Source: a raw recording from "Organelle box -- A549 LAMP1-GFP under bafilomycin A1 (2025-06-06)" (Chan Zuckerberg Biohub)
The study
Live A549 human lung adenocarcinoma cells, endogenously GFP-tagged at LAMP1 (a lysosome marker), were given bafilomycin A1 (5 or 50 nM), which blocks lysosomal acidification, or the vehicle DMSO, about 3 h or 20 h before imaging on a spinning-disk confocal. Nine fields were filmed per condition.

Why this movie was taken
It is one field of the uninfected, vehicle-only control, DMSO added 3 h before the first frame (well 04). Top left: LAMP1-GFP. Top right: brightfield, one plane. Bottom left: nuclear stain. Bottom right: merge, GFP green, nuclei magenta. 0.349 µm per pixel. There are only 4 frames, at 3, 4.65, 5.65 and 6.65 h after treatment, so cells can move, divide or detach unseen between them. GFP is a maximum projection that may not span the full cell depth. Fluorescence is reduced in size and shown at fixed contrast with gamma 0.7; the brightest parts can saturate. Bleaching, drift and focus are not corrected. Fields of one well may overlap and are not independent replicates. The field was not chosen for what it shows.

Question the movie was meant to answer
In vehicle-treated cells, what are the brightness, size and distribution of LAMP1-GFP signal and the state of the cells, and do they change over the four time points, as a baseline for the bafilomycin wells?

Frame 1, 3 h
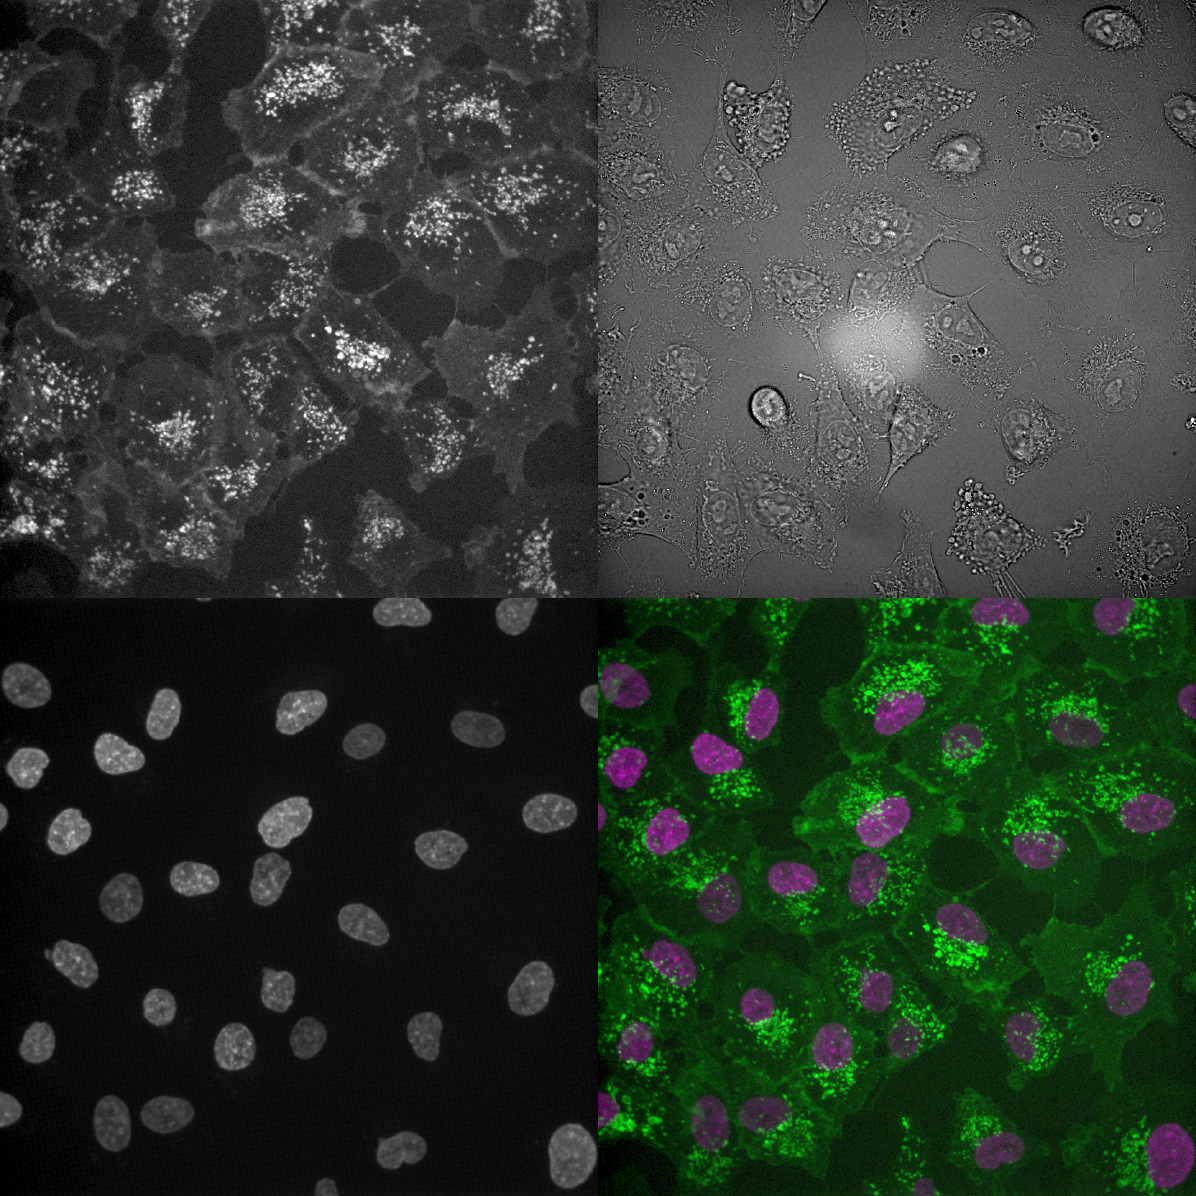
These A549 cells carry GFP on their own LAMP1, a heavily glycosylated protein of the late endosome and lysosome membrane. New LAMP1 leaves the Golgi and reaches lysosomes directly or by way of the plasma membrane and endocytosis (PMC13193097), while the V-ATPase pumps protons in to keep the lumen acidic for digestion. Bafilomycin blocks that pump. These cells received only DMSO, so they show the lysosome population the drug wells will be compared with; LAMP1-GFP reports membrane and position, not pH.

At 3 h, each cell holds many discrete lysosomes and late endosomes, mostly gathered beside the nucleus, often on one side, with fewer scattered outward. This fits dynein drawing them toward the microtubule-organizing centre while kinesins carry some to the periphery. Fainter LAMP1 traces cell edges and thin lamellae, probably a surface pool. Cells differ in how bright and tightly packed their clusters are, and the brightest may be saturated.

The cells are spread and subconfluent, many touching through thin lamellae around open gaps. Nuclei look interphase, with no condensed mitotic chromosomes; a few are indented or carry a small bud. Three cells are studded, mainly along their margins, with rounded bulges about 2 µm across. LAMP1 puncta stay gathered further in, so these are probably surface blebs rather than swollen lysosomes: places where the membrane bulges away from its actin cortex. The vehicle baseline is thus already heterogeneous.

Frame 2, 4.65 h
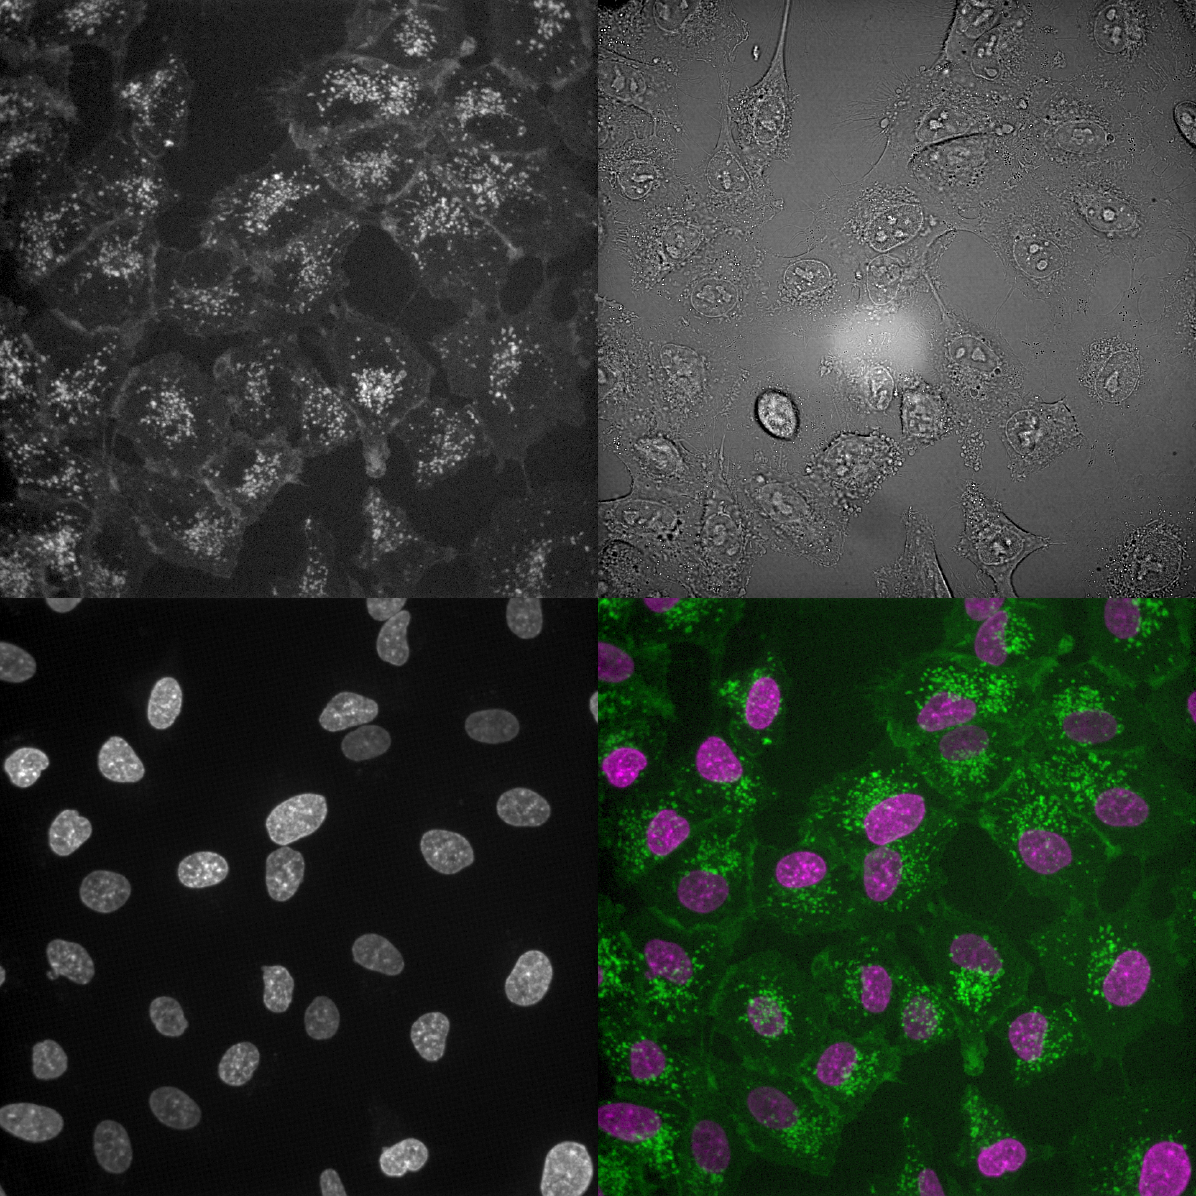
The cells keep crawling and reshaping while holding interphase nuclei, so the vehicle population is active. Nuclei shift by a median of about 2 µm per hour. One cell near the top moves about a nuclear length, 15 µm, to lie against its neighbour, leaving thin retraction fibres behind it, and that neighbour, domed at 3 h, has flattened. The bulges that studded three cells have largely gone while another cell lower in the field has gained them, so this probable blebbing is reversible and passes between cells. One of the three now has a long, thin process. It had been joined at the same corner to a cell that has since left view, so the process may be an attachment stretched as the two separated rather than a newly extended arm. The largest central nucleus widens and its shallow notch smooths, perhaps because the forces on it changed.

Perinuclear clusters loosen slightly in about two-thirds of cells, while most keep their side of the nucleus. Some outward transport along microtubules is plausible as cells reshape. Puncta lose about a quarter of their brightness without becoming clearly blurred, which makes a focus shift an unlikely main cause; bleaching could explain it, and dimming alone does not show lysosome loss. The nuclear stain meanwhile rises by about a third, unevenly between cells. Bafilomycin wells therefore need time-matched controls.

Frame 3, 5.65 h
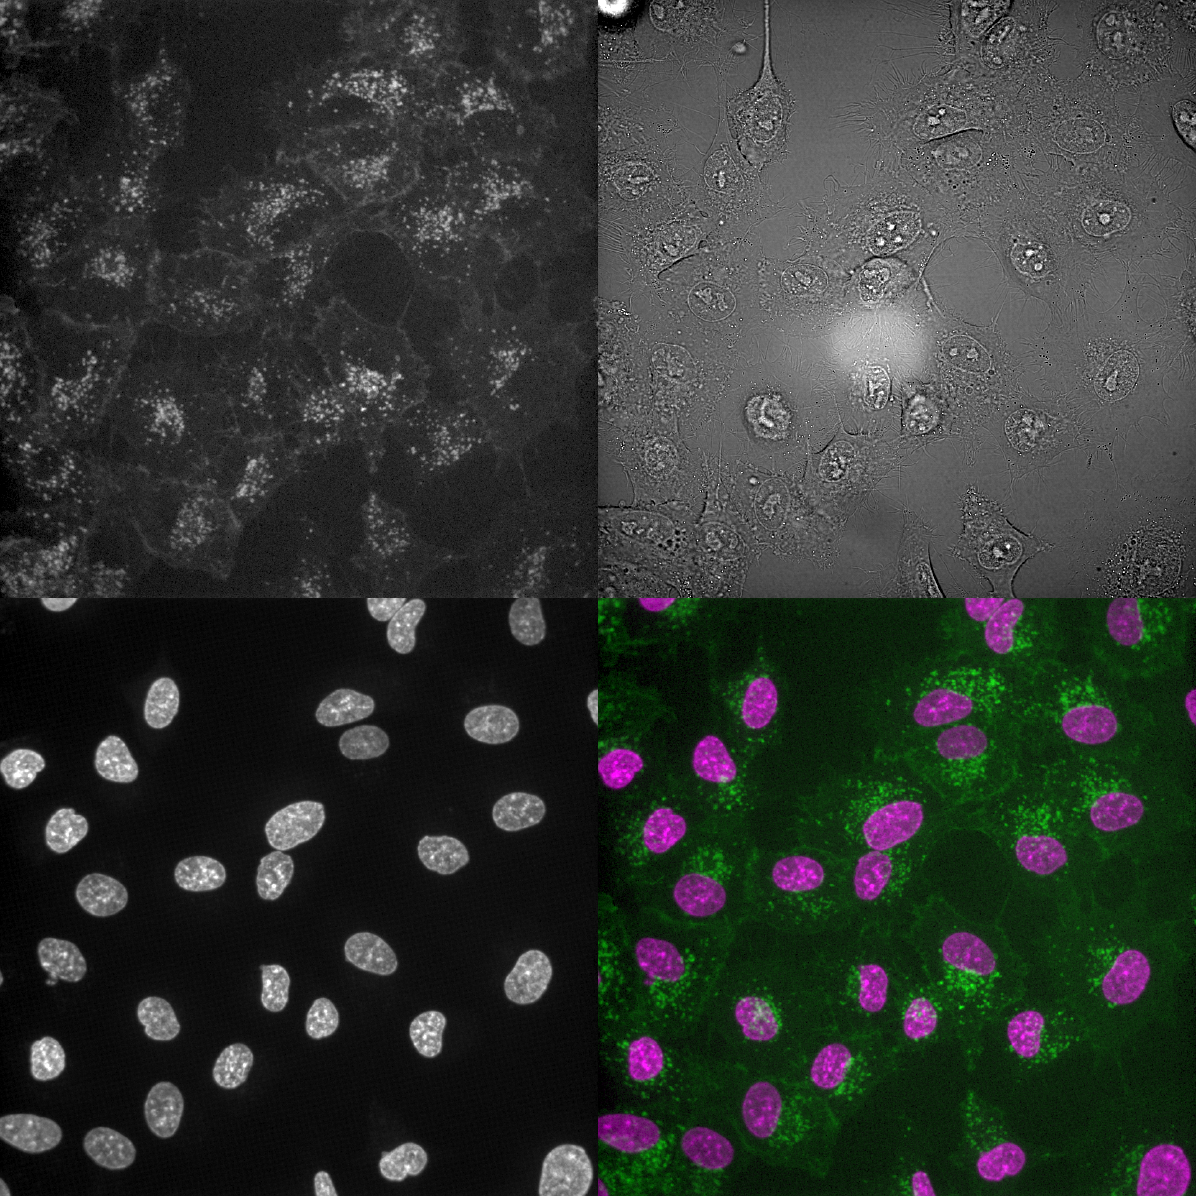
The cells flatten and reshape more than they travel this hour: nuclei shift by only about 1 µm. The domed cell below centre has a fainter margin in brightfield and a clearly visible nucleus, and that nucleus has spread in area by about a fifth since 4.65 h. The cell's LAMP1-lit margins were already broad, so the thick centre is probably flattening rather than the cell respreading. Its neighbour, which carried bulges at 4.65 h, has lost them and draws out pointed projections. Many margins now carry fringes of fine fibres, while the broad LAMP1-bright rims fade, consistent with ruffled edges thinning or drawing back and leaving retraction fibres. The cell near the top keeps its long process, so adhesion at the far end probably persists. A lower nucleus turns upright, its neighbour turns the other way, and the small nuclear bud now sits out on a visible stalk. No mitosis or clear cell loss is visible.

LAMP1-positive organelles still cap one side of many nuclei, and clusters are again about as compact as at 3 h, which gives no support to continued outward transport. Puncta lose another quarter of their brightness without broadening, and edge signal falls more steeply, roughly by half. Bleaching could explain the shared loss, while thinning edges may add the extra. The nuclear stain rises by about 60%, fitting continued dye uptake. None of this shows LAMP1 degradation.

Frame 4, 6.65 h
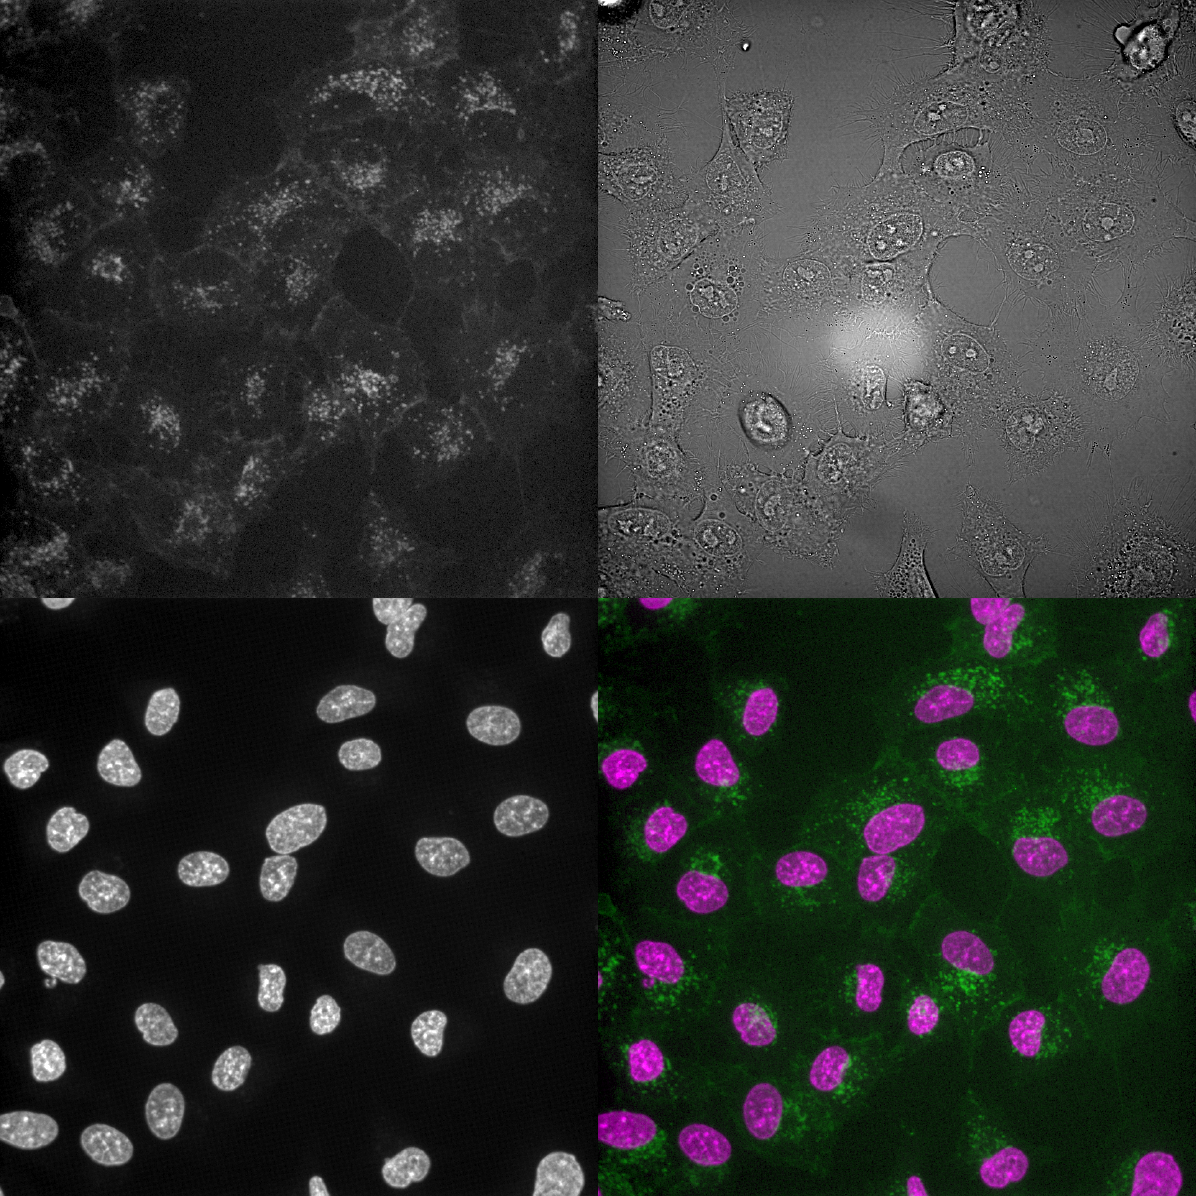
Adhesion and actomyosin contraction are remodelling several cells while lysosomes stay perinuclear. The cell near the top loses its long process and becomes broader and shorter, probably because the far attachment released and contractility pulled the tail in; the LAMP1-positive organelles at the base of the process have drawn back around the nucleus. In the touching upper pair, the lower cell pulls back from its partner. Fine strands still bridge the new gap, its nucleus moves about 4 µm away and shrinks by about a fifth, and its lysosomes pack more tightly. At upper right, a spread cell contracts into a thick body with bleb-like protrusions, and its nucleus narrows and indents. Retraction or early injury could explain this, but its chromatin shows neither mitotic condensation nor clear apoptotic fragmentation. The domed cell below centre again has a darker margin, but its nucleus stays as broad as at 5.65 h, so a height or focus difference is likelier than the cell rounding up.

Round droplets about 2 µm across appear around the nuclei of some cells at left. Those clear of the lysosome cluster lack a LAMP1 rim, so they are probably lipid droplets or other vacuoles rather than swollen lysosomes. The small nuclear bud keeps its place and its stalk.

LAMP1-GFP dims by another quarter. Clusters tighten slightly toward nuclei, with no enlargement of puncta. Each frame has cost a similar fraction although the first interval was the longest, as bleaching per exposure would predict, so distribution is a steadier vehicle baseline than brightness.

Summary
Motors move LAMP1-bearing lysosomes and late endosomes along microtubules, and inward transport usually gathers them near the centrosome. Throughout, most A549 cells keep this perinuclear cluster, often on one side of the nucleus, with scattered outer puncta and a weak LAMP1 pool, probably at the surface. Clusters loosen slightly at 4.65 h, return by 5.65 h and are a little tighter at 6.65 h. LAMP1-GFP dims at each time point.

Meanwhile the cells crawl and reshape, fastest before 4.65 h. Bulges on three cells at 3 h, probably blebs, have largely gone by 4.65 h, when another cell carries them. By then one cell near the top has joined a neighbour and another has a long process, which is gone by 6.65 h. By 5.65 h LAMP1-bright rims fade and fine fibres fringe many margins. By 6.65 h the joined pair is pulling apart, a cell at upper right has contracted into a thick, blebbing body, and LAMP1-negative droplets surround some nuclei. No mitotic chromosomes appear.

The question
The movie answers partly. All four frames show small, discrete LAMP1-positive puncta, mainly perinuclear, with strong cell-to-cell variation and no enlargement or lasting dispersal. Bright puncta stay about 0.9 µm across as imaged, near the limit of resolution, so true size is not measured. Their brightness falls by about 60% from 3 to 6.65 h, and edge signal by about 70%. Puncta lose about a quarter per frame despite unequal intervals, without blurring, and other vehicle fields and a 50 nM bafilomycin field dim similarly. Bleaching is therefore the likeliest main cause; some real LAMP1 loss cannot be excluded. The cells remain mostly attached and interphase, with one clearly contracted, possibly injured cell at 6.65 h. Distribution is the steadier baseline, and bafilomycin wells need time-matched comparison. One field cannot establish well-to-well variation, and without untreated cells it cannot show that DMSO is inert.

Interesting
1. Lysosome polarity survives reshaping. In about four-fifths of tracked cells the cluster lies within 45° of its starting direction from the nucleus after 3.65 h. In the upper pair the clusters stay on opposite outer sides of the nuclei before, during and after contact. Each cell may keep its centrosome axis, or the cluster may sit where most cytoplasm lies. The persistence is clear, the cause uncertain. Label centrosomes, image every few minutes and perturb dynein.

2. A nuclear bud at left is present in all frames. It shifts around the nuclear rim between 3 and 5.65 h, then stays put on a stalk. It could be a bleb or a forming micronucleus, reflecting a chromosome or lamina defect. That it is one bud throughout is likely, not certain, and separation is not shown. Test with frequent 3D imaging, lamin B1 and cGAS.

3. Nuclear stain more than doubles, and nuclei dim at 3 h catch up with or pass their neighbours. Signal summed over each nucleus rises too, so compaction alone cannot explain it. Slow, uneven dye uptake is the simplest reading. Variable efflux is possible, but other work found a Hoechst-excluding, ABCG2-rich fraction of only about 6% in A549 (PMC6000669), and the dye here is unnamed. Confidence is low. Inhibit ABCG2 with Ko143 and compare with a genetically encoded histone marker.

